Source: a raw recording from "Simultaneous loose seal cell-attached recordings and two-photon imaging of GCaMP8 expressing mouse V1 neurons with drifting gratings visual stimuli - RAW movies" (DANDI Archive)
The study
The authors test jGCaMP8 calcium sensors in layer 2/3 neurons of mouse primary visual cortex, imaging cell bodies and neuropil while a loose-seal pipette records action potentials from one neuron. The lightly anaesthetised mouse sees full-field gratings (0.05 cycles/degree, 1 Hz) with the contralateral eye.

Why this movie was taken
It is one of many recordings collected to compare fluorescence with spikes; it was not chosen for what it shows and may be uneventful. The virally delivered sensor is jGCaMP8f (brighter when calcium rises). Depth is about 99 µm. Top: fluorescence, fixed contrast. Bottom: dF/F of the same field against each pixel's 25th percentile in the clip, black -9.8% to white +68.5%. The recorded putative pyramidal neuron is about 24% from the left and 53% from the top of each panel; its electrical trace is not shown. Gratings: 135° 1.8-3.8 s, 360° 5.8-7.8, 135° 9.8-11.8, 90° 13.8-15.8, 270° 17.8-19.8, 180° 21.8-23.8, 90° 25.8-27.8, 225° 29.8-31.8. The excerpt is 32.8 s, 201 frames, each averaging 20 raw frames (122 Hz; about 0.16 s), so faster changes are blurred. Pixels 0.42 µm. Smoothed; motion and bleaching are uncorrected, so tissue shifts can also alter dF/F. The view may be rotated or mirrored.

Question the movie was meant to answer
Does fluorescence change in the recorded neuron, other cells or neuropil, when, and how does it relate to spikes and gratings?

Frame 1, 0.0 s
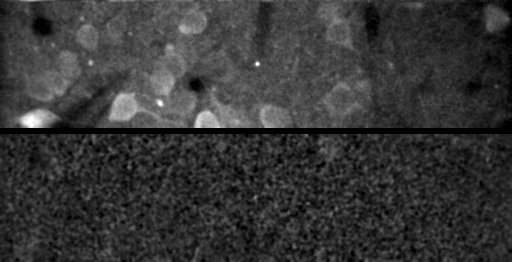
This is a patch of layer 2/3 in mouse visual cortex, where pyramidal cells and interneurons sit in a dense mesh of dendrites, axons and synapses, the neuropil. Visual input arrives through thalamus and layer 4. When a neuron spikes, voltage-gated channels admit calcium, jGCaMP8f binds it and brightens within milliseconds, and extrusion and buffering then let the signal fall. Many cells here are expected to prefer certain grating orientations or directions, so each grating should recruit a different subset, while neuropil pools many axons and dendrites.

Several somata carry sensor in the cytoplasm around a dimmer nucleus, as expected for a nucleus-excluded indicator. A few along the lower edge are brighter and more filled, which could reflect higher expression, higher resting calcium or poor health; brightness alone is not activity. Dark round and elongated gaps are probably blood vessels, and the oblique dark band reaching toward the recorded cell's position may be the pipette or its shadow. That cell does not stand out from the neuropil.

No grating is due until 1.8 s, and the network looks near rest: dF/F is mostly fine-grained noise, with only a faint patch over a soma near the top, right of centre, too weak to call a transient.

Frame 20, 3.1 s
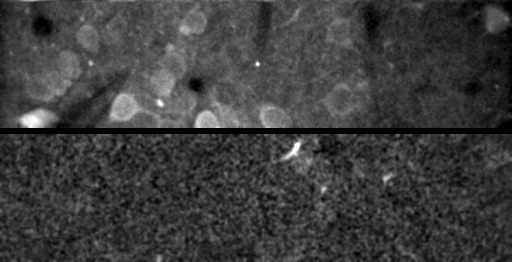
The first 135° grating recruits local neuropil. From about 0.3–0.5 s after onset the neuropil brightens by a few per cent across the field, probably pooled calcium in many dendrites and axons, as reported in layer 2/3 of this area (PMC5519560). The strongest local event is one thin, slightly bent process between the elongated vessel and the upper soma to its right. It is already visible at 3.0 s, doubles by 3.1 s, and appears in fluorescence too. It is probably a dendrite whose calcium rose through back-propagating spikes or local synaptic and NMDA-receptor input; an axon is also possible.

Two small spots nearby brighten at 2.3 s and again, together, at 3.1 s, and a spot near the upper-left soma flashes at 2.1–2.5 s. These are probably boutons, spines or short dendrites, and grating drive is plausible, but one trial cannot show it.

The recorded neuron fired one spike at 2.6 s. Its fluorescence rose no more than noise and the surrounding neuropil allow, so this spike is not resolved here.

The soma at the upper edge faded and the process of the bright lower-left cell became less distinct at 3.1 s, so a small focal shift may add to some of these signals.

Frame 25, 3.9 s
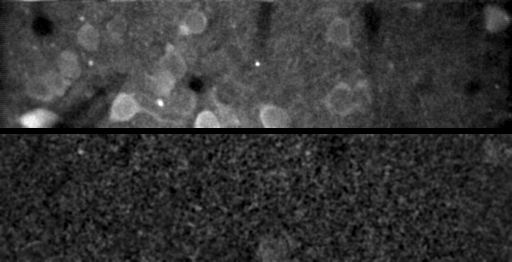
During the second half of the 135° grating, calcium rises in small neurites, in one cell body and in the pooled neuropil, and most of it ends with the grating. The two spots that brightened at 3.1 s stay raised through 3.8 s and drop within one sample of offset, as sustained visual drive and a fast sensor would produce. The bent process fades by 3.4 s and returns at about half strength at 3.8 s, so it too probably received fresh calcium.

A spot near the upper-left soma, which had flashed at 2.1–2.5 s, jumps again at 3.4 s to about 65% dF/F and fades over half a second. A small rounded body beside the next soma along the upper edge does the same, at 2.5 and 3.4 s. The intervals are close to one cycle of the 1 Hz drift, so phase-locked input is possible. Two spots beside the lower-right soma flare too briefly to interpret.

The soma in the far upper corner gives the clearest cell-body transient so far, reaching about 24% at 3.4 s and returning to rest by about 4 s, probably from a short run of spikes. Just after offset the neuropil is quiet, although sharper soma outlines show that focus has shifted again. The recorded neuron shows no clear transient.

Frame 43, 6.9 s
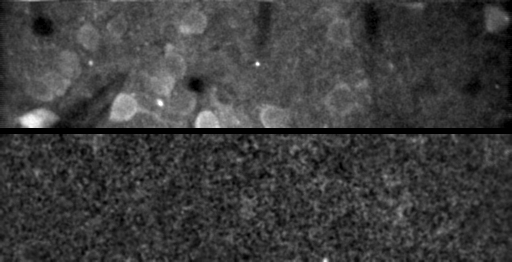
Calcium signalling continues without a grating, pointing to spontaneous or lingering network activity. At 4.9–5.1 s, over a second after offset, a short neurite segment between the two right-hand somata and a thin, bent process farther right brighten together, then vanish. They are probably stretches of dendrite or axon crossing the plane, perhaps of one neuron or sharing input. A soma at the upper edge, above the upper soma, rises to about 20% at 5.1–5.2 s and declines over most of the next second, probably through a few spikes.

Paired spots just beyond the lower-right soma peak at 5.1 and again at 5.7 s. Because they appeared before the 360° grating began, it cannot have started this activity, which probably comes from boutons or spines.

During the grating the neuropil is raised by a few per cent in most of the field, most strongly at right, and stays up through 6.9 s. This sustained rise is probably pooled synaptic and spiking activity, though focal drift may contribute. A spot at the lower edge also lights up from 6.4 s. The recorded neuron fired a single spike at 5.0 s without a resolvable calcium signal.

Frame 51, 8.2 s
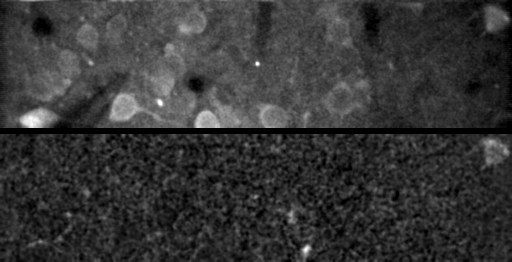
The soma in the far upper corner climbs steadily in calcium, probably because it fires repeatedly. Its dF/F begins to rise around 6.6 s, midway through the 360° grating, reaches about 13% by 7.4 s and 17% by 8.2 s, and passes grating offset without a clear step. At 7.4 s the rise looks stronger around the rim than in the middle, consistent with cytoplasmic sensor around a nucleus. It is still smaller than this cell's brief peak at 3.4 s, but slower and longer lasting. Because jGCaMP8f decays quickly, such a climb needs continued calcium entry, and its persistence after offset suggests spontaneous or network-state firing as much as visual drive. Most other somata show no comparable rise.

The pooled neuropil stays raised to the end of the grating, then falls. Curved neurites at right brighten weakly at 6.6 and 7.2 s. A spot at the lower edge flickers from 6.4 to 7.4 s and once more at 7.9 s. At 8.2 s, two short segments near the lower-right somata brighten, the lower one clearly in fluorescence too; they may be parts of one dendrite. Thin lines around the lower-left bright cell more likely reflect movement. The recorded neuron remains without a clear transient.

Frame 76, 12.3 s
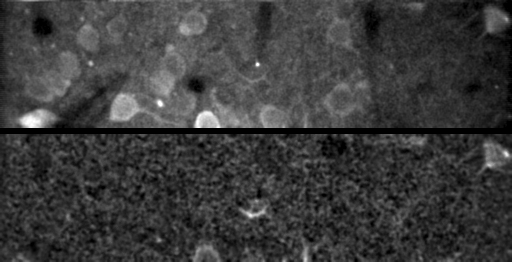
The recorded neuron gives its one visible calcium transient: as its pipette registers two spikes at 9.3–9.5 s, between gratings, a faint soma-sized patch at its position brightens by about 6–8% dF/F above the local neuropil at 9.4–9.5 s, and is gone by 9.7 s. So small and short a signal fits two spikes reported by jGCaMP8f in a dim cell, and shows how easily single spikes are lost here.

The far upper corner soma stays calcium-loaded past the 360° grating, probably through continued firing. It climbs to about 44% at 10.2–10.3 s, half a second into the 135° grating, yet falls to about 15% by 11.0 s and is almost gone by 11.8 s. A small spot beside the left-hand somata follows the same slow rise.

Two bright spots near the right-hand somata flash together at 10.2 and again at 11.2 s, one drift cycle apart. They are the spots that brightened in the first 135° grating, so phase-locked visual drive to one neuron or to co-tuned neurites is a strong possibility.

At 12.3 s, after offset, a mid-field arc, a lower-edge soma and the corner cell with its fine processes brighten together while another soma darkens. Focal shift probably contributes, though real calcium entry may add to it.

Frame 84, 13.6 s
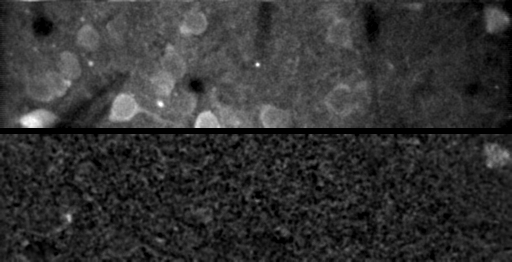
With no grating on screen, the far upper corner soma stays calcium-loaded. Its dF/F fluctuates between about 19 and 29% from 12.3 to 13.6 s without a steady fall. Since jGCaMP8f would decay well within this time, ongoing spontaneous firing is probable. A small spot at the edge of the left-hand somata, on the other side of the field, is raised over the same period and is strongest at 13.6 s. It also rose and fell with the corner soma around 3.4 s and between 7 and 11 s. It may be a bouton of that cell or of another neuron sharing its input; the shared course makes a purely local focal artefact less likely.

The mid-field arc leaves only a faint trace at 12.5 s and is gone by 12.8 s. The lower-edge soma drops to less than half its 12.3 s rise in one sample, and the corner cell's fine processes fade over the same step. This joint reversal fits a brief tissue jerk, but short calcium transients could still explain the arc and the soma.

The thin line beside the left-hand spot follows a soma border and may be movement. Another spot, near the lower edge, flashes at 13.4 s in fluorescence too, then vanishes, like a brief neurite transient. The recorded neuron shows no clear transient.

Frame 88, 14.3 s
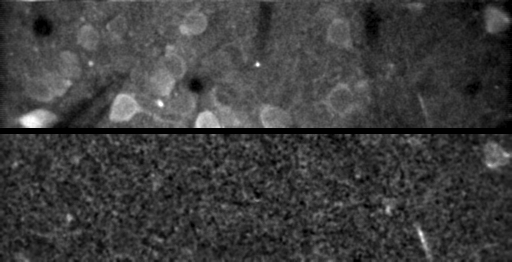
About half a second into the 90° grating, a thin, nearly straight process in the right-hand neuropil becomes strongly calcium-loaded, probably a dendrite or axon crossing the plane. It is already faint in fluorescence at 13.9 and 14.1 s, then brightens sharply by 14.3 s. A small cluster of spots between it and the lower-right soma hints at a rise at 14.1 s and is clear at 14.3 s, perhaps boutons or spines. Visual drive is plausible, but one trial cannot separate it from the ongoing spontaneous events.

Soma rims and dim nuclei also sharpen at 14.3 s, so a focal shift may have brought the process further into view, although its selective brightening favours some real calcium entry.

The far upper corner soma remains raised across grating onset, with no clear step; its brighter rim and edge at 14.3 s could reflect that shift. The spot beside the left-hand somata has weakened since 13.6 s but persists. The recorded neuron shows no clear transient.

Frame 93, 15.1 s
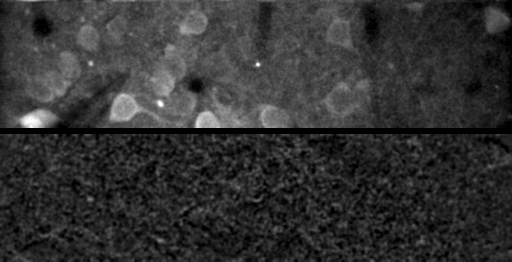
The far upper corner soma finally loses its raised calcium while the 90° grating is still on. Its dF/F remains high at 14.4 s, weakens from 14.6 s and is indistinguishable from background by 15.1 s. Its sustained firing has probably slowed or stopped, letting extrusion clear the calcium. The fall spans several samples, but a dark edge beside the cell and thin border lines elsewhere at 15.1 s show renewed movement, which may exaggerate the final drop.

In the neuropil, the straight right-hand process fades by 14.4 s and is almost gone by 14.6 s, fitting a brief calcium transient; the neighbouring spots vanish sooner. At 14.8 s a branched process between the elongated vessel and upper soma flashes, weakens by 14.9 s and disappears by 15.1 s. Its fork suggests a dendritic branch point. It lies near the 3.1 s event, but a shared identity is uncertain, as is any link to the grating.

The left-hand spot is gone by 14.6 s. The recorded neuron shows no clear transient.

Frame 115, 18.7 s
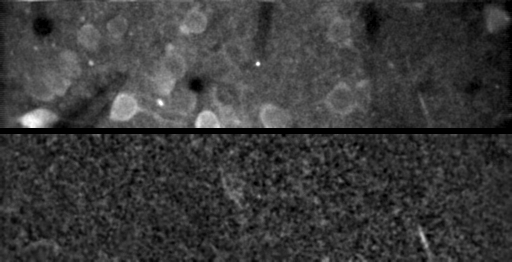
A straight process in the right-hand neuropil is calcium-loaded again about 0.9 s into the 270° grating: it is faint at 18.0 s, just after onset, and strong at 18.7 s in fluorescence too. It probably is the neurite that flashed early in the 90° grating. These gratings share an orientation but drift in opposite directions, so orientation-tuned drive is an attractive guess. However, soma rims and dim nuclei sharpened both times, so focal movement may also help reveal it. The pooled neuropil rises with it, from about 0.4 s after onset, as it did during earlier gratings.

Between gratings, paired spots just beyond the lower-right soma brighten at 16.2 s, fade by 16.9 s and return at 17.5 s, before onset. This fits repeated spontaneous calcium entry in boutons or spines. That soma also rises weakly at 16.2–16.4 s, perhaps through modest spiking.

At 17.9 s a small bright spot with a fainter soma-sized patch below it flashes between the recorded neuron's position and the round vessel, and is fading one sample later, probably a brief firing of a cell there. It begins within about 0.1 s of grating onset, too early to credit the grating.

At 18.7 s a faint ring-like soma left of the elongated vessel comes into view, probably partly through focal shift. The corner soma stays near baseline, and the recorded neuron shows no clear transient.

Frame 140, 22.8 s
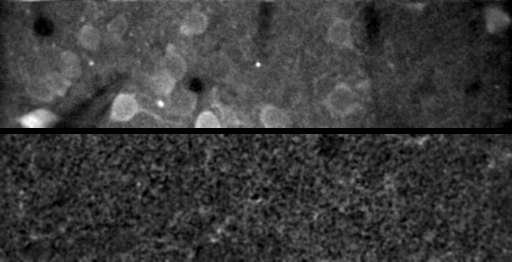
The far upper corner soma enters another period of raised calcium, probably through repeated firing. Its dF/F rises from 18.9 s, midway through the 270° grating, varies through offset, holds near 15–17% from 21.0 to 22.0 s, and eases to about 10% by 22.8 s, an hour-glass of rise and decline slower than jGCaMP8f alone would give. The dim centre at 20.7 s fits cytoplasmic sensor around a nucleus. As in the earlier episodes, this rise outlasts its grating, which suggests spontaneous or network-state activity more than simple visual drive, though focal drift may contribute.

The straight right-hand neurite peaks at 18.9–19.0 s, dims, recovers at 19.5 s while the grating is still on and once more, weakly, at 20.0 s, just after offset. Repeated calcium entry is likely, and most of it falls within the grating. The pooled neuropil peaks in the same second half of the grating.

At 19.8 s, as the grating ends, two neurites by the left-hand cells brighten together: a bent process beside the left-hand somata and a compact spot above the bright lower-left cell. They stay up to 20.3 s and are gone by 20.5 s, probably two parts of one neuron. Other spots at 20.0 and 21.5 s are brief, perhaps boutons or spines. At 22.8 s, paired dark and bright edges around the compact mid-field spot indicate tissue movement. The recorded neuron shows no clear transient.

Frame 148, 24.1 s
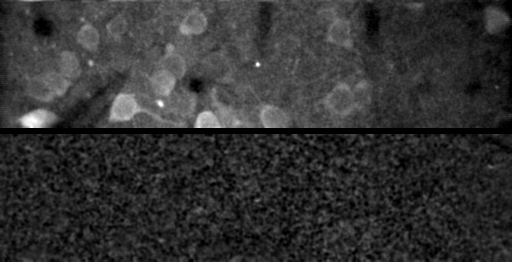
The lower-right soma gives its clearest calcium transient so far, about 1.2 s into the 180° grating, probably from a short burst of spikes. Its dF/F rises around the rim and in a process descending from it at 23.0 s and peaks near 30% at 23.1 s, so calcium probably entered both cell body and proximal dendrite. The signal is more filled and weaker at 23.3 s, less than half its peak at 23.5 s, and fades over the next half second, as expected of fast jGCaMP8f after brief firing with perhaps a few trailing spikes. The outline sharpens at 23.0 s and the soma at the upper edge darkens, so a focal shift may exaggerate the rise and alter its shape. Onset followed over a second of grating, and one trial cannot show tuning.

The neuropil, most clearly at right, is raised during the second half of the grating and peaks at 23.0–23.1 s, probably shared visual input, then falls at offset. A spot at the lower edge flashes at 23.3 s and fades by 23.6 s, when a thin neurite near the upper soma brightens briefly.

By 24.1 s, after offset, the neuropil is quiet, though sharper soma outlines again suggest refocusing. The recorded neuron shows no clear transient.

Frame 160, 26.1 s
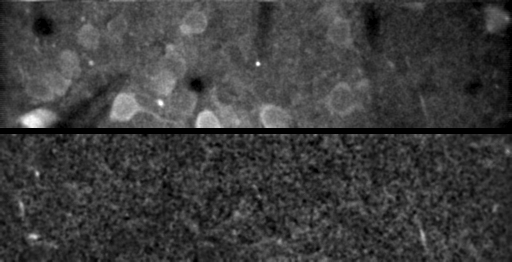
A left-hand soma fires what is probably a short burst between gratings. Its calcium is unremarkable at 25.1 s, jumps at 25.4 s with a bright rim and dimmer centre, drops sharply by 25.7 s and is nearly gone by 26.1 s. That is the fast decay expected of jGCaMP8f; neighbouring outlines hold fairly steady, so focal drift is an unlikely cause. Another soma, at the upper edge just above the upper soma, is raised at 24.8 and 25.1 s and fades over the next half second, probably through a few more closely spaced spikes. Its position makes some of the earlier ambiguous patches there more plausibly activity of this cell. Paired spots beyond the lower-right soma flash again at 25.1 s.

At 26.1 s, 0.3 s into the 90° grating, what is probably the same straight right-hand neurite lights up for a third grating of this orientation. This strengthens the tuning guess, but soma rims sharpen again and short segments also appear among the left-hand somata, so refocusing may contribute. The recorded neuron shows no clear transient.

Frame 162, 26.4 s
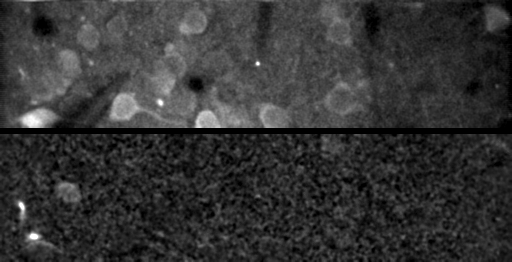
A left-hand soma probably fires a brief burst about 0.4 s into the 90° grating. Its dF/F is near background at 26.1 s, jumps at 26.2 s in a bright rim around a dimmer centre, and is already weaker and more evenly filled at 26.4 s. This fits calcium entering the cytoplasm, then being cleared. Its position matches the cell that fired between gratings at 25.4 s, so visual drive is plausible but unproven.

Two neurite segments, a bent process beside the left-hand somata and a compact spot above the bright lower-left cell, strengthen from 26.1 to 26.2 s and stay strong at 26.4 s, in fluorescence too. The same pair brightened together at 19.8–20.3 s, so continued calcium entry into one neuron looks likelier than refocusing. They rose before the soma and outlast its peak, so they may belong to another neuron.

The straight right-hand neurite is weaker and blurred at 26.2 s and gone by 26.4 s, a short response despite the continuing grating. Thin edges along the bright lower-left and corner cells at 26.4 s probably reflect movement. The recorded neuron shows no clear transient.

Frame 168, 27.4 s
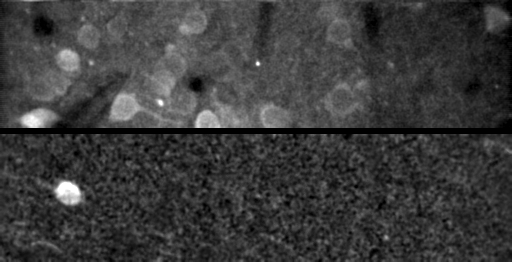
A left-hand soma, the one that fired at 26.2 s, now gives the largest cell-body transient so far, late in the 90° grating. Its calcium falls after 26.2 s, with a small rebound at 26.7 s, to about 8% by 27.1 s. It then rises modestly around the rim at 27.2 s and jumps at 27.4 s to nearly 60% dF/F, close to saturating the display, and the soma stands out in fluorescence. A faint process leading away from it brightens too, probably a proximal dendrite invaded by back-propagating spikes. Neighbouring cells hold steady, so a strong burst is far likelier than refocusing. The two main rises are about 1.1 s apart, near one cycle of the 1 Hz drift, so phase-locked drive is possible, but the rebound between them and the burst between gratings caution against assuming it.

The two neurite segments fade together at 26.6 s and are gone by 26.7 s, supporting a shared parent. The upper-edge soma rises from 26.6 s, peaks at 26.9 s and clears by 27.2 s, like brief spiking. The pooled neuropil climbs again late in the grating. The recorded neuron shows no clear transient.

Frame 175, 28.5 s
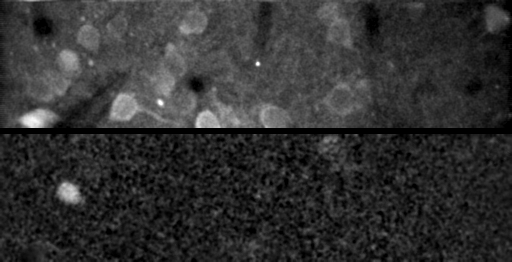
The left-hand soma keeps firing, probably in a longer, denser burst than its earlier ones, carrying calcium past the end of the 90° grating at 27.8 s. Its dF/F is saturated from 27.6 to 28.0 s, but fluorescence shows two steps: about 110% above rest at 27.6 s, a slight dip, then at least 158% at 27.9 s. It falls to about 85% at 28.2 s and 40% at 28.5 s. The fall, roughly halving in a quarter of a second, suggests a few trailing spikes or the slower jGCaMP8f decay reported after spike trains (PMC12045362). The late signal fills the soma, perhaps because calcium above and below the nucleus, or within it, contributes.

A process leading away from this cell is visible at 27.6 s and extends farther, with a branch, at 27.9 s, supporting a spike-invaded dendrite. The spot beside the soma may be the neighbouring bright spot displaced by movement.

At 28.0 s, just after offset, the next left-hand soma toward the upper edge fires: a rim of about 20% dF/F appears around a dim nucleus, with a thick process rising from it, probably its proximal dendrite. It halves within one sample, as after a brief burst.

The corner soma peaks at 27.9 s and clears by 28.2 s, and the upper-edge soma rises weakly at 28.5 s. The recorded neuron shows no clear transient.

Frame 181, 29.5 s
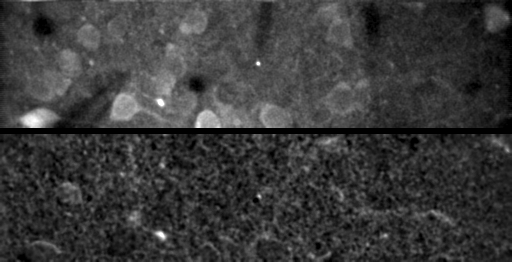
The left-hand soma is still clearing the calcium from its large burst, with no grating on screen. It falls steadily from about 40% above rest at 28.5 s to 13% at 29.5 s, over a second and a half after its peak. With no renewed jump visible, slow extrusion of a large load, lingering sensor decay, nuclear calcium or tapering spikes are all possible. Meanwhile the upper-edge soma reaches about 25% at 28.7 s, dips, and rises again at 29.2 and 29.5 s, probably through several spontaneous spikes.

Small neurites become active too. A spot between the right-hand somata and a thin process farther right appear together at 29.0 s, in the places where a similar pair flashed at 4.9 s, so they may again be parts of one neuron or share input. A process is longer on that side at 29.5 s. Then the compact bright spot beside the lower cell with the long process brightens strongly in a single sample, with a hazy patch just below the recorded neuron's position. These may be parts of one neurite, but the tissue is beginning to drift sideways and paired edges appear at the mid-field spot, so the spot is uncertain. The recorded neuron fires no spikes here, so the patch is not its response.

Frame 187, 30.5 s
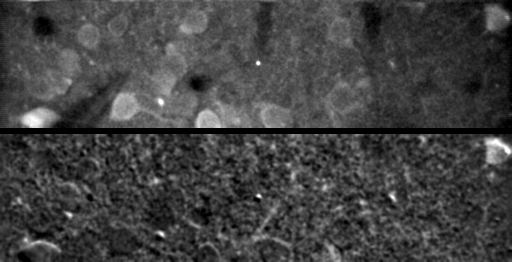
The 225° grating that began at 29.8 s drives two spots near the right-hand somata together: both rise at 30.0 s, 0.2 s after onset, peak at 30.2–30.3 s and are falling by 30.5 s. They are the spots that flashed in both 135° gratings, and one lies on a bent process descending from the upper edge. Their shared timing suggests one neuron or a common visual input. The pooled neuropil also rises a few per cent.

The far upper corner soma begins another calcium-loaded episode, probably through successive spikes. Only its edge is raised beforehand, which fits movement. Its body then fills between 30.0 and 30.2 s and climbs past 30% by 30.5 s, when it is bright in fluorescence too. Visual drive is possible, but this cell has also been active between gratings. Its fine processes and other soma rims sharpen at the same time, so refocusing may add to the rise. The spot beside the left-hand somata climbs with it, as in earlier episodes.

Another right-hand spot strengthens from 30.0 to 30.5 s, perhaps a bouton or spine. The thin process seen at 29.5 s is gone one sample later, and the patch below the recorded neuron's position fades by 30.0 s. The recorded neuron shows no clear transient.

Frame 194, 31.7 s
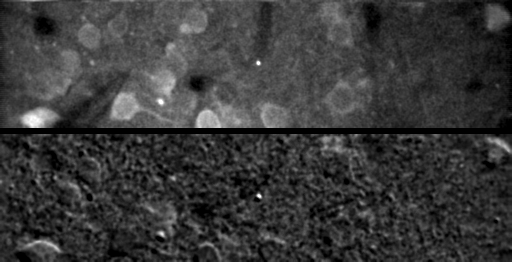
A soma between the recorded neuron's position and the round vessel probably fires a brief burst about 1.7 s into the 225° grating. Its calcium is unremarkable at 31.3 s, jumps by more than 20% at 31.5 s with its rim brightest and fluorescence clearly raised, and is down by about a third at 31.7 s, a decay compatible with jGCaMP8f after a few spikes. Other outlines sharpen at 31.5 s, so movement may shape the rim, but no neighbour brightens as much.

The far upper corner soma peaks above 40% at 30.7–31.0 s, then falls steadily, keeping little more than an edge by 31.7 s, so its firing probably slows while the grating is still on. The spot beside the left-hand somata peaks at 31.0 s and falls with it. Some right-hand neuropil spots also fade over this step, so refocusing may exaggerate the drop, but the pooled neuropil declines as well.

An oblique mid-field neurite fades by 30.8 s, a spot right of the compact mid-field spot flashes at 31.2 s, and the upper-edge soma rises weakly at 31.7 s. By now sideways tissue drift leaves bright and dark edges along many outlines. The recorded neuron shows no clear transient.

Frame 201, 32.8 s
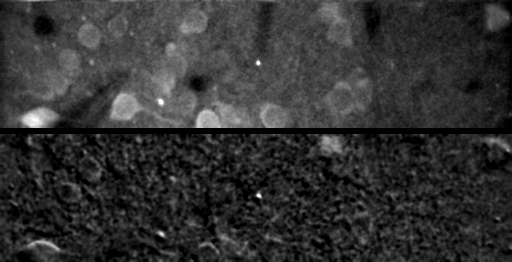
The upper-edge soma probably fires several spikes as the 225° grating ends at 31.8 s. Its dF/F, already raised at 31.7 and 31.8 s, jumps at 32.0 s, peaks near 47% at 32.1 s with fluorescence brighter too, and has weakened by 32.5 s. It remains moderately raised through 32.8 s, so a few trailing spikes probably slow the return to baseline. The patch stays in place while soma outlines nearby change only slightly, making calcium entry likelier than refocusing. An offset response is possible, but this cell was also active between gratings around 5, 25 and 29 s, so spontaneous firing fits equally well.

The soma near the round vessel is close to baseline by 31.8–32.0 s, consistent with a brief burst. The corner soma's body is back near baseline; its persistent bright edge, like that of the bright lower-left cell, reflects sideways tissue displacement. Faint lines below the upper soma are too inconsistent to call neurite transients. The pooled neuropil has fallen since offset. The recorded neuron shows no clear transient, in line with its electrical silence since 9.5 s.

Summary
When a layer 2/3 neuron spikes, calcium enters through voltage-gated channels, jGCaMP8f brightens, and buffering and extrusion return the cell to rest. Here cell-body firing was sparse and occurred both during and between gratings, while the pooled neuropil rose by a few per cent during most gratings. The recorded neuron fired four spikes; only the pair at 9.3–9.5 s gave a visible rise. Thin processes and spots, probably dendrites, axons, boutons or spines, flashed throughout, some repeatedly and together. The far upper corner soma peaked at 3.4 s and then had long raised episodes (6.6–11.6 s, 12.3–15 s, 18.9–23.6 s, 30–31.7 s), probably repeated firing. The lower-right soma fired at 23.1 s. A left-hand soma rose at 25.4 and 26.2 s, then gave the largest transient, peaking at 27.9 s at 158% or more and fading by 29.5 s; its neighbour fired at 28.0 s. The soma near the round vessel rose at 31.5 s, and the upper-edge soma around 5.1, 24.9, 26.9, 28.7 and 32.1 s. Lateral drift was under half a micrometre but grew after 29 s, and focus shifted at times, so weak signals remain uncertain.

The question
Fluorescence changes in all three. The recorded neuron's two spikes at 9.3–9.5 s, outside any grating, coincide with its largest rise, 6–8% above local neuropil for about 0.3 s. Its single spikes at 2.6 s (in a grating) and 5.0 s (between gratings) are not resolved, as is common for one-spike events in population-scale imaging with older sensors (PMC8060029). With so few spikes its visual tuning cannot be judged. Other somata change clearly, often without a grating. The neuropil averaged about 3% brighter during gratings than before them, clearly in all but the first 90° grating, which gave only a brief rise; no shift of the grating times fitted better. Grating-driven neuropil responses are known in this layer (PMC5519560). Small focus changes may add to this, and most directions appear once, so tuning is not shown.

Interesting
1. Two spots near the right-hand somata brighten together in both 135° gratings, with flashes at 10.2 and 11.2 s, one drift cycle apart, and again in the 360° and 225° gratings, but hardly in the 90° ones. This suggests one neuron, or co-tuned neurites, driven by grating phase and direction. Confidence is moderate. Test: repeat directions at several temporal frequencies and trace both spots to their parent.

2. The corner soma holds raised calcium for seconds, across grating onset or offset, and a small spot on the other side of the field follows it closely. The spot could be its bouton or share its network input. Confidence is moderate that calcium is raised, low on the link. Test: record or stimulate the corner cell, identify its type and image its axon.

3. Probably the same straight right-hand neurite brightens most at 14.3, 18.9 and 26.1 s, in gratings of one orientation axis, with only weak rises in the 180° and 225° gratings. Confidence in tuning is low to moderate: it also brightens weakly after offset at 20.0 s, and refocusing coincides. Test: randomised repeats with blanks, a structural marker, and tracing the neurite to its soma.

